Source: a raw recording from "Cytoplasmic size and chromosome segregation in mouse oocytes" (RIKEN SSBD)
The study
The authors artificially halve or double the cytoplasm of mouse oocytes, film these and control oocytes through meiosis I, and test whether cytoplasmic size affects the acentrosomal spindle and chromosome segregation.

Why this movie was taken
The collection was made to compare oocytes with different amounts of cytoplasm. Whether this oocyte is halved, doubled or a control was not recorded, nor was the stage at the first frame. Left panel: confocal fluorescence, a maximum projection of 11 planes 4 µm apart. Green (EGFP channel) is probably spindle microtubules and magenta (mCherry channel) probably chromosomes; both are inferred, as the archive names no markers. Right panel: transmitted light, middle plane only. Field 53 µm (0.119 µm per pixel), so a large cell may not fit. 200 frames, about 4.87 min apart, 0 to 968.7 min; 22 are missing and black. Jumps of the whole field are probably the microscope re-centring, so continuity of the object in view should be checked. Images are smoothed, gamma 0.8, with fixed contrast per channel; a weak channel can show mostly background. Bleaching is uncorrected. Not chosen for its content; it may be uneventful.

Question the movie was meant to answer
How do the spindle and chromosomes behave over time in this oocyte, and does the cell divide during the recording?

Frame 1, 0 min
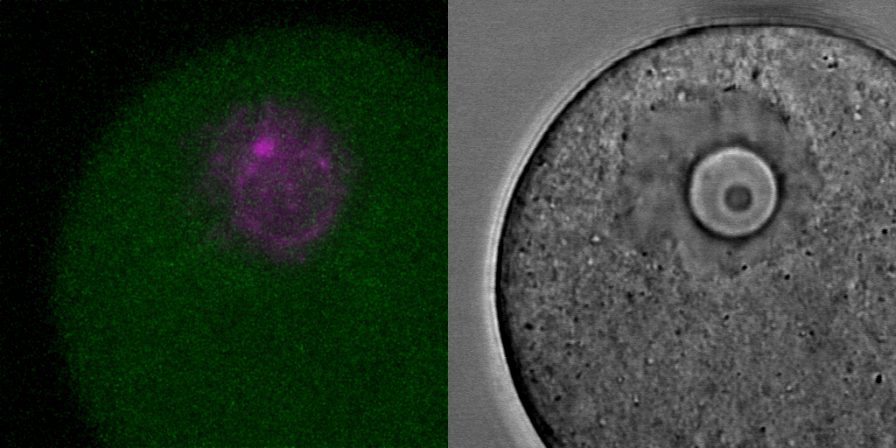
This mouse oocyte is still in prophase I or just leaving it, with its nucleus, the germinal vesicle, probably intact or only starting to break down. A granule-free nucleoplasm about 20 µm wide surrounds a round, vacuolated nucleolus about 10 µm across. The probable chromosome marker rims the nucleolus and brightens at one spot, probably clustered centromeric heterochromatin. In other studies, this "surrounded nucleolus" arrangement marks transcriptionally silent oocytes competent to mature. Fainter marker fills the nucleoplasm, perhaps unbound reporter retained by the envelope, but the nuclear border is irregular and shows no crisp envelope, so early breakdown cannot be excluded. The probable microtubule reporter is diffuse through the cytoplasm, with no spindle or bright asters.

Normally, Cdk1–cyclin B activation dissolves the envelope and chromosomes condense into bivalents. Lacking centrioles, the oocyte builds its spindle from many microtubule-organizing centres and chromatin-driven nucleation, sorting them into two poles over hours. Actin then moves the spindle to the cortex, where anaphase I and a small polar body follow. The experiment asks whether cytoplasmic volume, which sets the supply of spindle components and dilutes nuclear factors, alters spindle form and segregation accuracy. The nucleus already lies off-centre in the visible part of the cell, but the oocyte exceeds the field, so its full size is unknown.

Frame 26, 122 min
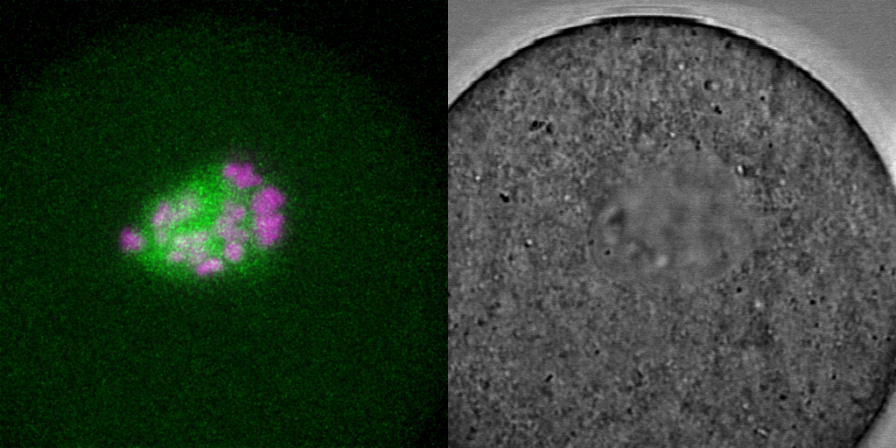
The oocyte has resumed meiosis: between 68 and 73 min its nucleus broke down, and it is now in prometaphase I, building a spindle around condensed chromosomes. Until 68 min the nucleus persisted, with a smooth outline and a round nucleolus, so the early breakdown I left open at 0 min had not happened. Chromatin was already drawing into thicker strands while the envelope held. A faint microtubule patch stood at the nuclear margin by 19–24 min, and a second was visible on the opposite side by 68 min, so microtubule nucleation, probably from organizing centres, began well before breakdown.

At 73 min the outline had vanished, only a small remnant of the nucleolus was left, and the strands had shortened into compact bodies, probably bivalents. By 83 min these stood apart with weak microtubules among them. Polymerization then intensified, giving an oval mass about 17 by 13 µm at 122 min, probably fed by organizing centres and chromatin-driven nucleation. Bivalents lie scattered, many at its edge, with no metaphase plate or clear poles. In other mouse oocytes, bivalents likewise spread over the surface of a microtubule ball before it becomes bipolar. The dimmer cytoplasm may reflect tubulin recruitment or bleaching.

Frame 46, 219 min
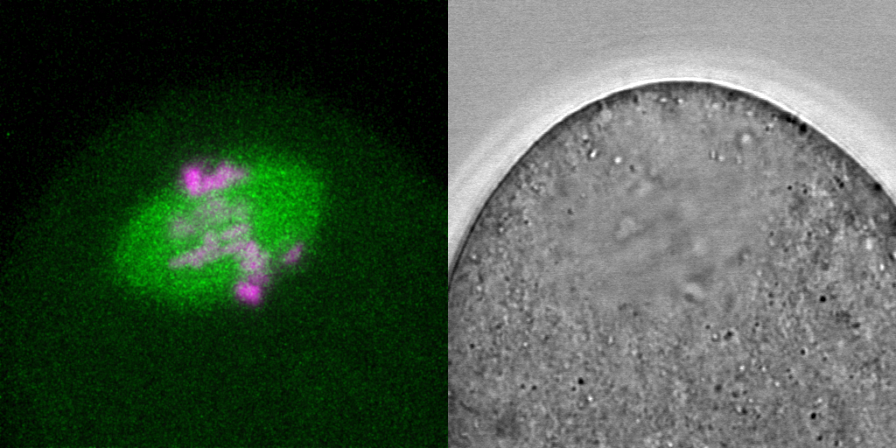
The oocyte has turned its microtubule ball into a bipolar spindle and is now gathering its bivalents toward the equator, in late prometaphase I. Until about 160 min the ball mainly thickened while separate bivalents spread over its surface, many at its rim. It then lengthened from about 18 to 26 µm between 166 and 195 min at nearly constant width, and it is now about 25 by 15 µm with broad ends. Elongation probably reflects kinesin-5 pushing antiparallel microtubules apart, as KIF11 does in other mouse oocytes (PMC12457643), while organizing centres sort to opposite ends, though no discrete centres are visible.

Congression followed quickly. Bivalents occupied about 22 µm of the spindle's length at 180 min, but only about 13 µm by 204 min, centred near its middle, and they now form an uneven band there. Some are drawn out along the spindle axis, suggesting tension from opposite poles, but one still lies off the band, so there is no tight metaphase plate. The granule-poor zone has widened with the spindle, which probably excludes organelles. The chromosomes' distance from the nearest visible cortex has fallen from about 23 to 18 µm since 122 min, but rotation of the oocyte could mimic migration. There is no anaphase.

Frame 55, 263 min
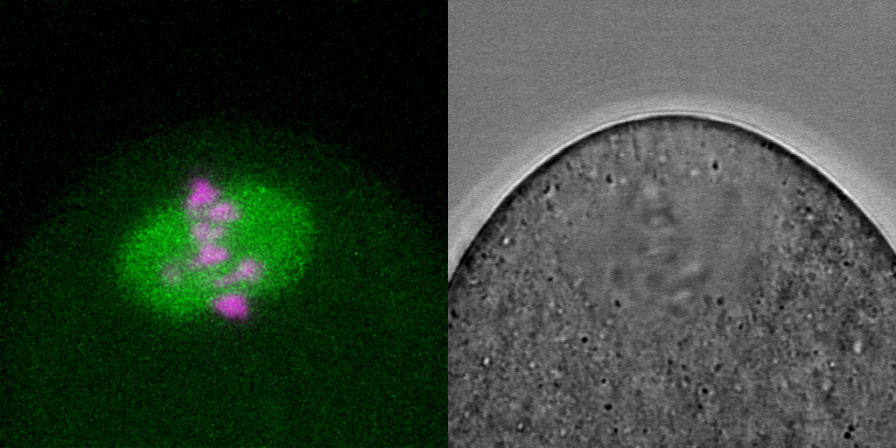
The oocyte is congressing its bivalents on a stable bipolar spindle, and the equatorial band has tightened but is not yet a finished metaphase plate. Progress is uneven. Around 234 min the bivalents were spread widely along the spindle, with one well out in one half, and most then drew back toward the middle by 263 min. A bivalent still lies to each side of the band. Many bodies stretched along the spindle axis through the middle of the interval, which fits homologous kinetochores being pulled toward opposite poles. The back-and-forth spread probably reflects chromokinesin pushing and repeated correction of attachments, which in other mouse oocytes remain unstable for hours.

Bivalents at the rim protrude beyond the microtubules, so the band spans the spindle's full width. The spindle appears slightly shorter, about 24 µm, though tilt could explain that. Its long axis still runs roughly parallel to the nearest cortex and its distance from it changes little, so clear migration is not supported. Anaphase has not begun.

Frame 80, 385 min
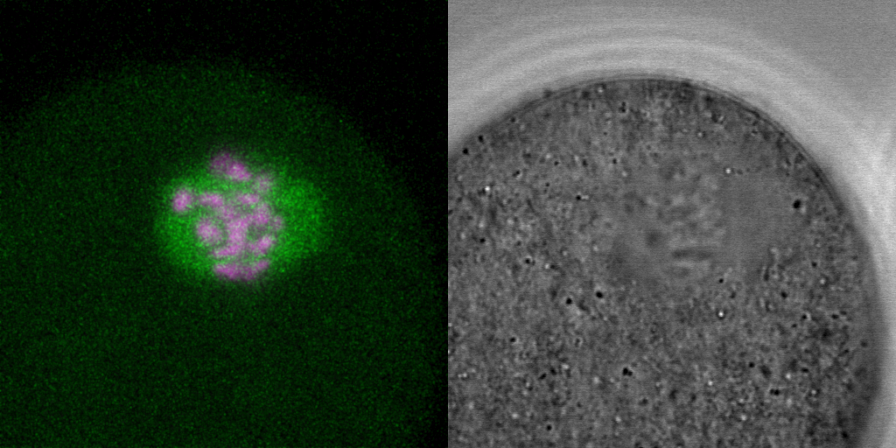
The oocyte remains in prometaphase I: its bivalents loosened along the spindle for about an hour, then gathered again without yet forming a tight plate. From about 287 to 346 min they spread through the spindle as separate rods, mostly stretched parallel to its axis, covering up to 16 µm of its length, with some at the spindle margin. This was not anaphase, because by 355 min they had drawn back into a central band about 10 µm deep, which persisted to 380 min. At 385 min they look slightly looser again. The parallel stretching fits bi-oriented homologues still joined by chiasmata, with uneven pulling and attachment correction probably displacing them.

The spindle changes its apparent orientation and length, measuring about 19–21 µm now, and tilt within the projection probably explains much of that. Tilt does not explain the whole earlier spread, however, because the band stayed compact at 375–380 min with an equally short spindle. The slight loosening at 385 min coincides with one of the shortest projections, so it may be only tilt. One end now points more toward nearby cortex, but the spindle centre remains about 15 µm away, so migration is still unproven. Unaligned or weakly tensioned bivalents may help keep the checkpoint active. No polar body has formed.

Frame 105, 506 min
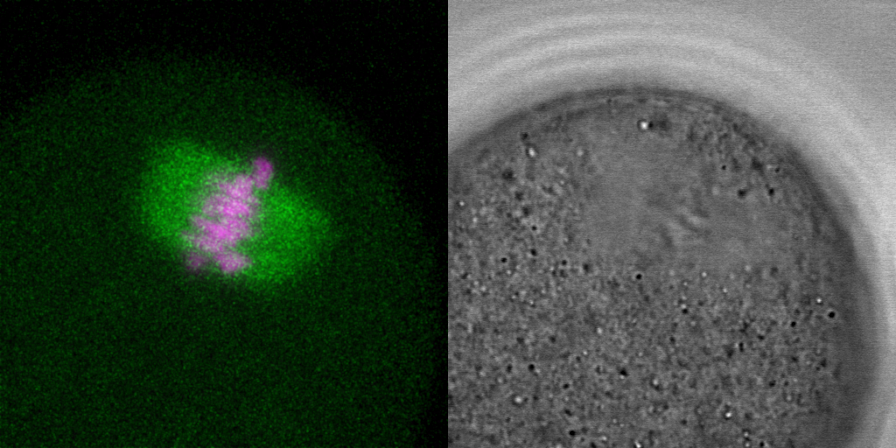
The oocyte has brought most of its bivalents into a lasting equatorial band and is now in late prometaphase or early metaphase I. Individual bivalents were still spread through the spindle at 404 min. By 424 min they lay across its middle, and the band persisted while the spindle changed orientation. It now spans about 14 µm, is only 6–7 µm thick and has microtubules filling both halves, which fits more balanced pulling on bi-oriented homologues. One or two bivalents still protrude at the rim, so alignment is incomplete and the spindle checkpoint could remain active.

The spindle measures about 24 µm again, which supports tilt as a major cause of its apparent shortening at 385 min, though part of the chromosome spread then was probably real. One pole now lies closer to the cortex than the other, but the spindle centre remains roughly 14–15 µm away. This shows reorientation, perhaps with rotation of the whole oocyte, rather than clear migration. The homologues have not separated.

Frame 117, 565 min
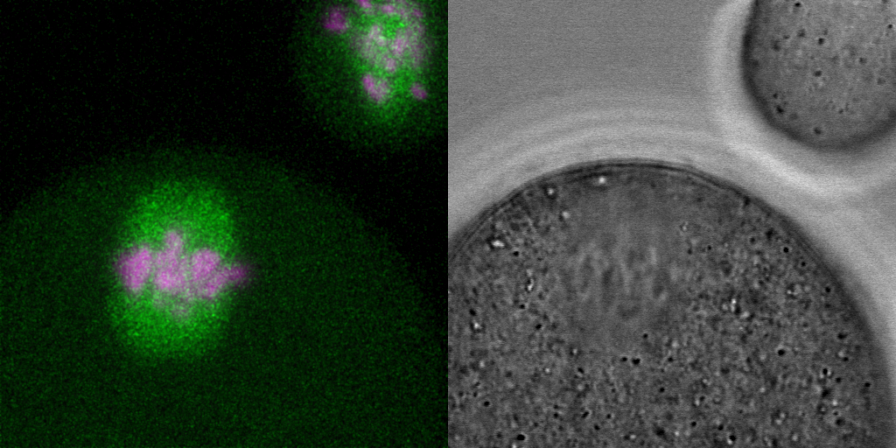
The oocyte is holding its bivalents in a persistent equatorial band, still in late prometaphase or early metaphase I about eight hours after nuclear breakdown. The band stays near the middle through every change of spindle orientation, which suggests that bipolar attachments now dominate. Bivalents still protrude at the spindle rim, and at 565 min some bodies sit toward each half. This looser plate may be partly tilt, because the spindle also appears shorter, about 21 µm. There is no separation into two sets.

The spindle swung by tens of degrees between 506 and 516 min while the surrounding granule pattern changed, so the oocyte probably rolled. One broad end now faces the cortex, only a few micrometres away, and the spindle centre is about 12–13 µm from it. It was about 18 µm away at 219 min and about 15 µm at 385 min, so a slow net approach to the cortex is likely, though rolling and the single optical plane prevent proof of migration.

The small rounded body entering view has its own microtubule mass and many scattered chromosomes. It cannot be this oocyte's polar body, since this oocyte still holds its undivided band. It could be a small separate cell or a polar body shed by a neighbouring oocyte.

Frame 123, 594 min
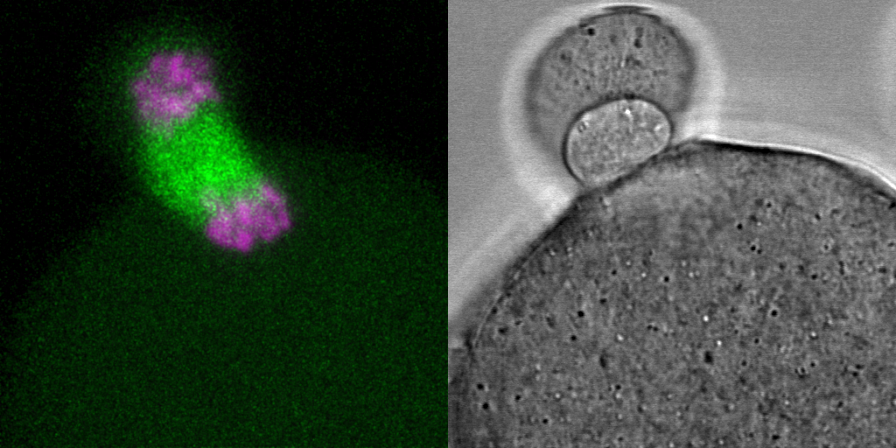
The oocyte has gone through anaphase I and is extruding its first polar body, roughly 8.5 h after nuclear breakdown. Chromosomes spread along the spindle axis from 574 to 579 min, and this time the spread did not reverse. By 584 min two sets stood about 8 µm apart beneath a bulging, granule-poor cortex; by 594 min they were about 18 µm apart. APC/C has presumably triggered securin and cyclin B destruction, letting separase cleave arm cohesin and release the chiasmata.

The chromosomes now cap both ends of a bright microtubule midzone, consistent with shortened kinetochore fibres plus sliding and elongation of the central spindle. The outer set lies in a rounded polar body about 20 µm wide, while the inner set stays in the oocyte. The midzone still links the two, so abscission is not shown. No lagging chromosome is evident now, but equal segregation cannot be counted in projection. The small clear vesicle over the neck may be a bleb or attached fragment.

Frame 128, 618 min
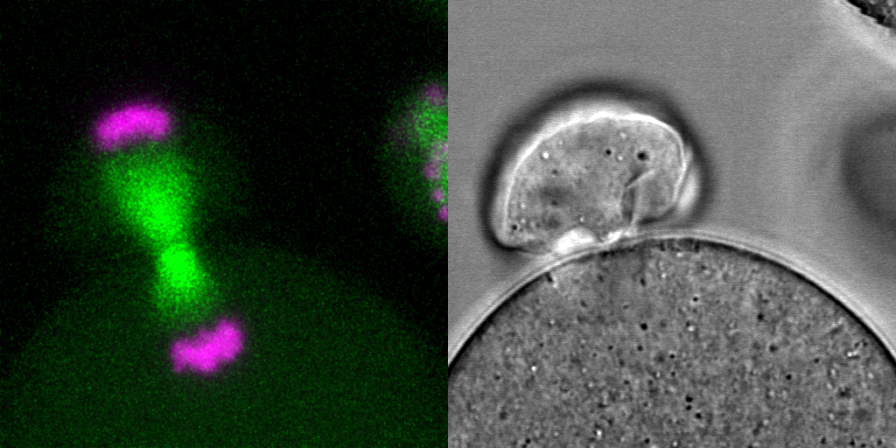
The oocyte has moved through late anaphase into telophase I, and its cytokinetic ring is pinching the central spindle at the polar body neck. The chromosome sets moved fast at first, from about 18 µm apart to 25 µm by 604 min, then levelled off near 27–28 µm by 613 min. Antiparallel sliding probably drove this elongation until overlap ran low and the outer set reached the polar body's far cortex, where it now lies.

The midzone narrowed from roughly 9 µm to 3–4 µm at its waist. A thin signal-poor line crossed it by 613 min, probably an early midbody where dense overlap proteins exclude the reporter. Actomyosin contraction presumably bundles the microtubules here, but they still span the neck, so abscission is unproven.

Each set has flattened into a compact bar separated from the midzone by a microtubule-poor gap, suggesting loss of kinetochore fibres. No lagging chromatin shows. The oocyte's surface has rounded smoothly again; no metaphase II spindle has formed.

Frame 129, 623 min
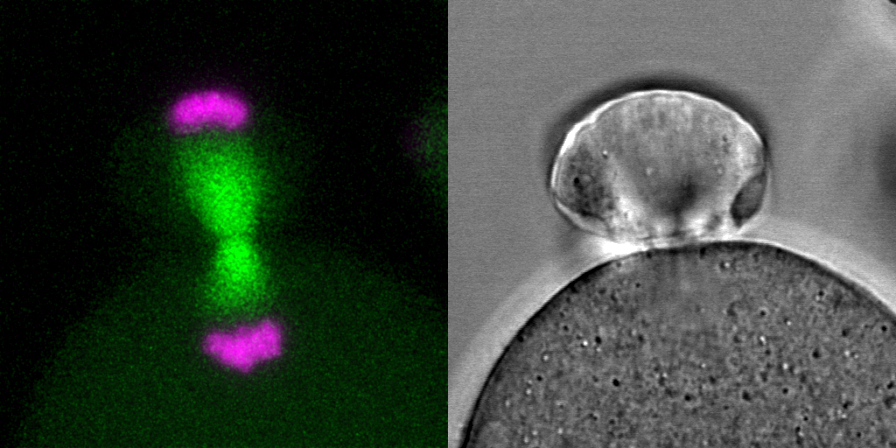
The oocyte remains in telophase I: its spindle has stopped elongating, and the midzone still connects it to the polar body. The chromosome sets stay about 28 µm apart, within error of 618 min, so anaphase B appears finished. Each set is still a compact bar at the far side of its half-spindle, with no chromatin visible in the bridge.

The waist remains about 4 µm wide. The brightest microtubules beside it, on the oocyte side, have dimmed slightly, and the signal-poor line is less distinct. This could be early midzone disassembly, but tilt or bleaching could also explain it, and abscission is not shown.

The polar body has changed from a creased, lopsided lobe into a smoother dome about 25 µm wide, and the spindle axis stands more nearly perpendicular to the oocyte surface. Cortical relaxation may be rounding it, though rolling would also change the profile in this single transmitted-light plane.

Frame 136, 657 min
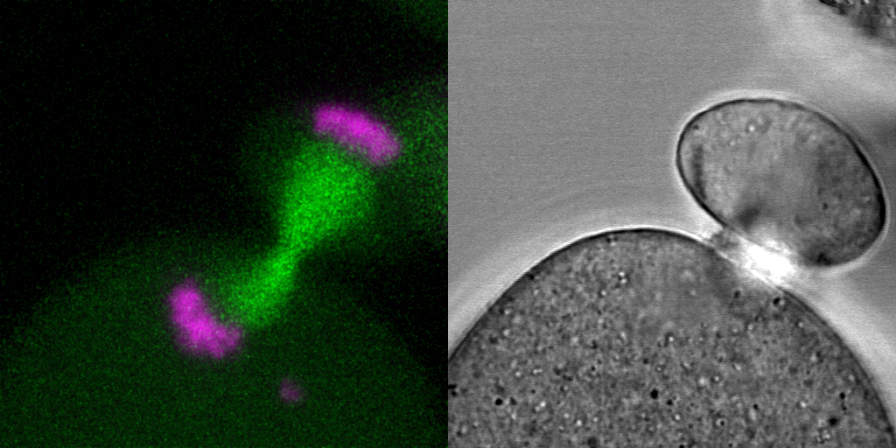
The oocyte is in late telophase I, and a small body carrying the probable chromosome marker has appeared apart from its retained set. It shows at the set's edge at 633 min, stands clear by 643 min, then lies progressively farther off, from about 8 to 13 µm, dimming as it goes. At 2–3 µm across it could be a chromosome that failed to stay with its group, but it might be a fragment or marker aggregate. The oocyte rolled meanwhile, carrying the polar body along, so rotation may have exposed a body previously hidden behind the set. My earlier statements that no stray chromatin showed therefore do not establish clean segregation.

The midzone's waist has thinned from about 4 to 3 µm and its microtubules have dimmed, most clearly on the oocyte side, consistent with late constriction and disassembly, though bleaching may contribute. Microtubules still cross the neck, so abscission is unproven. The main sets remain compact, about 28 µm apart, without a metaphase II spindle. The polar body has rounded into a smooth oval, probably as its cortex relaxed.

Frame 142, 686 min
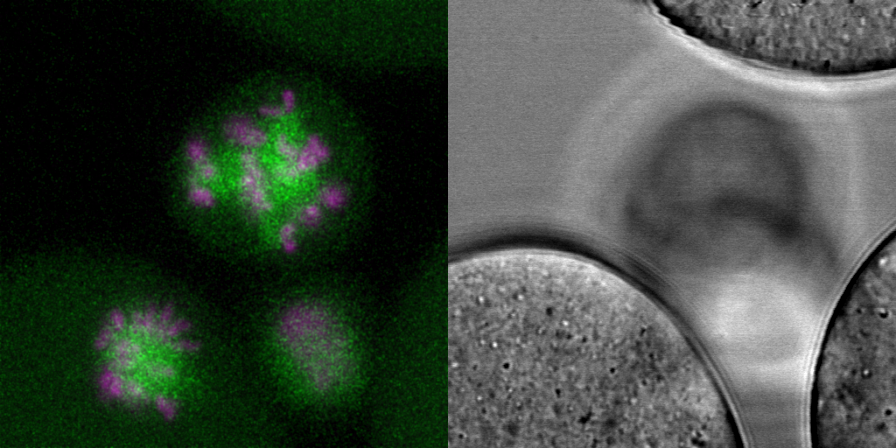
The oocyte has lost its microtubule link to the polar body and is probably entering prometaphase II. The bridge thinned to a thread at 667 min, was barely continuous at 672 min and was gone by 677 min. Cytokinesis is probably finishing, though a membrane connection could remain unseen.

From 667 min the retained bar loosened. By 686 min separate bodies, probably sister-chromatid pairs, surround a microtubule mass about 10 µm wide. Cdk1 has probably risen again, keeping chromosomes condensed and driving spindle assembly without interphase. Rolling may give an end-on view, but the loosening began while the bridge was still visible.

The other oval is the polar body, displaced beside the oocyte and out of the transmitted-light focal plane; its hazier chromatin may be defocus or decondensation. The rounded body with scattered chromosomes is probably the neighbouring cell seen at 565 min, not a divided product. The stray chromatin body moved about 16 µm from the retained set, then went out of view, so its fate is unknown.

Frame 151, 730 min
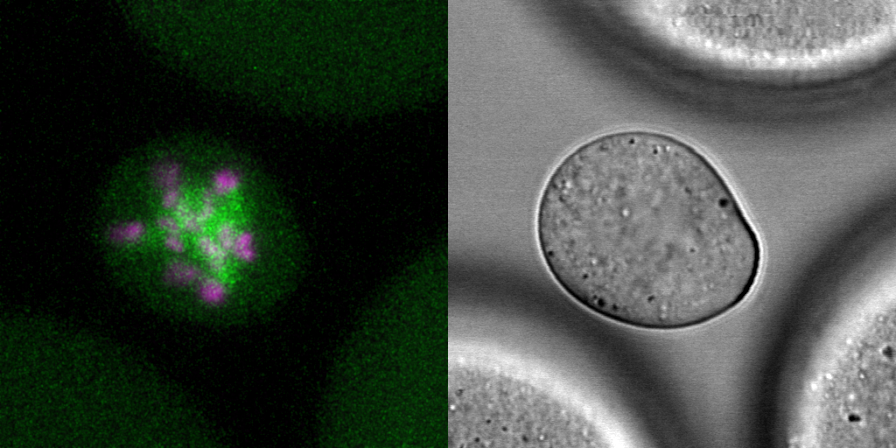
The oocyte has reassembled a bipolar spindle for meiosis II, and the recording has then lost it. The round microtubule mass of 686 min had elongated by 701 min to at least 20 µm, cut off by the field edge. By 711 min the chromosomes lay in a band about 12 µm wide, with microtubules reaching poleward from it. Rolling from an end-on view could account for part of this apparent elongation. The band fits congression toward metaphase II, where mouse oocytes normally arrest, but arrest itself was not shown. This oocyte's polar body faded out of view beside it between 691 and 711 min, and the spindle left view after 720 min.

By 730 min the tracking has settled on the small body that was already separate before this oocyte divided, a different cell about 24–26 µm across. Its chromosomes stay scattered around an irregular, at times three-cornered microtubule mass with no clear poles or plate. It is about the size of the polar body just shed, so it may be the polar body of a neighbouring oocyte. In a companion recording from this collection, a shed polar body also kept condensed chromosomes and rebuilt a microtubule mass. That one became bipolar, so small volume alone need not prevent two poles. Later frames should not be read as this oocyte's fate.

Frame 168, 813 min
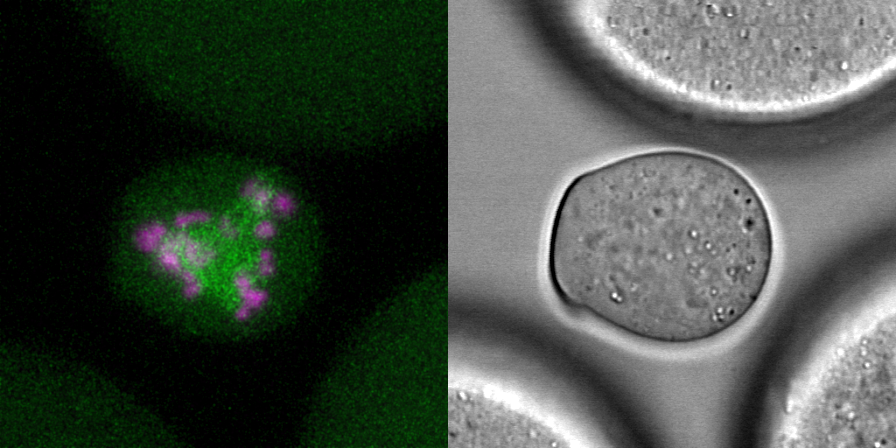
The small cell remains in a prolonged prometaphase-like state, and nothing here reports the fate of the oocyte followed earlier. Its chromosomes stay condensed and separate around a microtubule mass that becomes more clearly three-cornered by 784–813 min. By 813 min the chromosome groups gather near the corners, with centres about 9–11 µm apart in an array up to 19 µm across. This suggests forces pulling toward more than two poorly focused poles, so there is no common plate; a tilted spindle could contribute. No chromosome sets separated and no furrow completed.

One shouldered cortical bulge and a cluster of granules on roughly the opposite side both travel about halfway around the cell, so it probably rolls. The bulge persists, most sharply at 798–813 min, and may be a contractile actomyosin domain induced by nearby chromatin. In mouse eggs, chromatin, and even injected DNA-coated beads, induces an actin cap and myosin ring in the overlying cortex (PMC3179692).

A body that looks ring-shaped at 769 min could be a bivalent, but one view near the resolution limit cannot decide between meiosis I in a cytoplasm-poor cell and a neighbouring oocyte's polar body.

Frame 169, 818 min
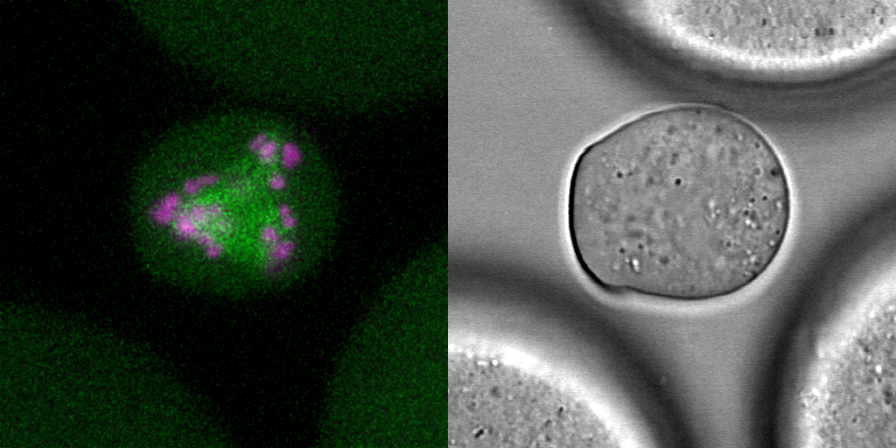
The small cell keeps its three-cornered, prometaphase-like spindle over these five minutes and does not move toward division. Its chromosome groups stay at the corners with about the same spacing, so they are neither gathering into a plate nor separating. The microtubule mass between them still lacks two clear poles.

The cell as a whole has turned by roughly 15°, because the chromosome triangle and the shoulders of the cortical bulge rotate by a similar amount in the same direction. The spindle therefore moves with its cortex rather than swinging inside it, which strengthens my earlier reading that the cell rolls.

The bulge continues to face the nearest chromosome group, which lies about 3 µm beneath the surface. That lasting match fits chromatin locally polarizing the overlying actomyosin cortex, as Ran-GTP does in other mouse oocytes, though neither actin nor Ran is imaged here. Its shoulders have not deepened into a furrow.

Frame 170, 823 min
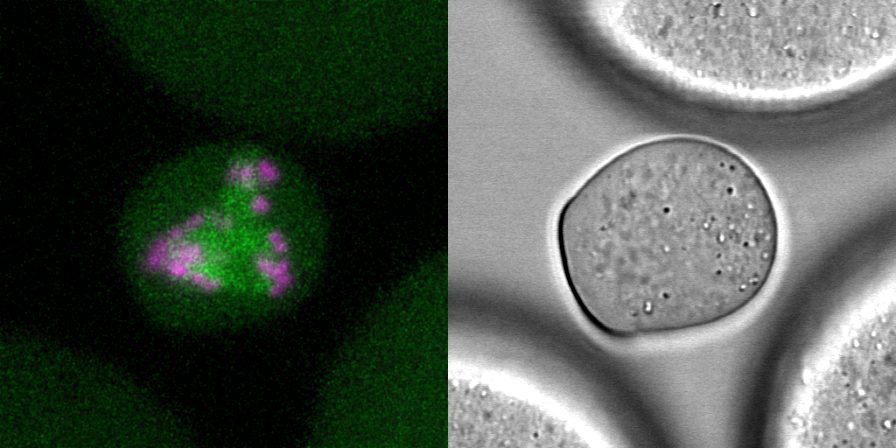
The small cell is still stalled in its prometaphase-like state, with no division step in these five minutes. Its chromosomes stay condensed in three groups around one microtubule mass that has neither two clear poles nor a plate. The group centres remain about 10–12 µm apart, unchanged within half a micrometre, so nothing suggests segregation.

The chromosome triangle and the cortical bulge turn together again by about 10°, while the granules in the focal plane change, so the cell is probably also rolling out of plane. The displacement shared with neighbouring cells is probably re-centring, not migration.

The bulge keeps its width of about 16 µm and still faces the nearest chromosomes. Its shoulders look slightly smoother, perhaps from altered cortical tension or a new optical section, and do not suggest an advancing furrow.

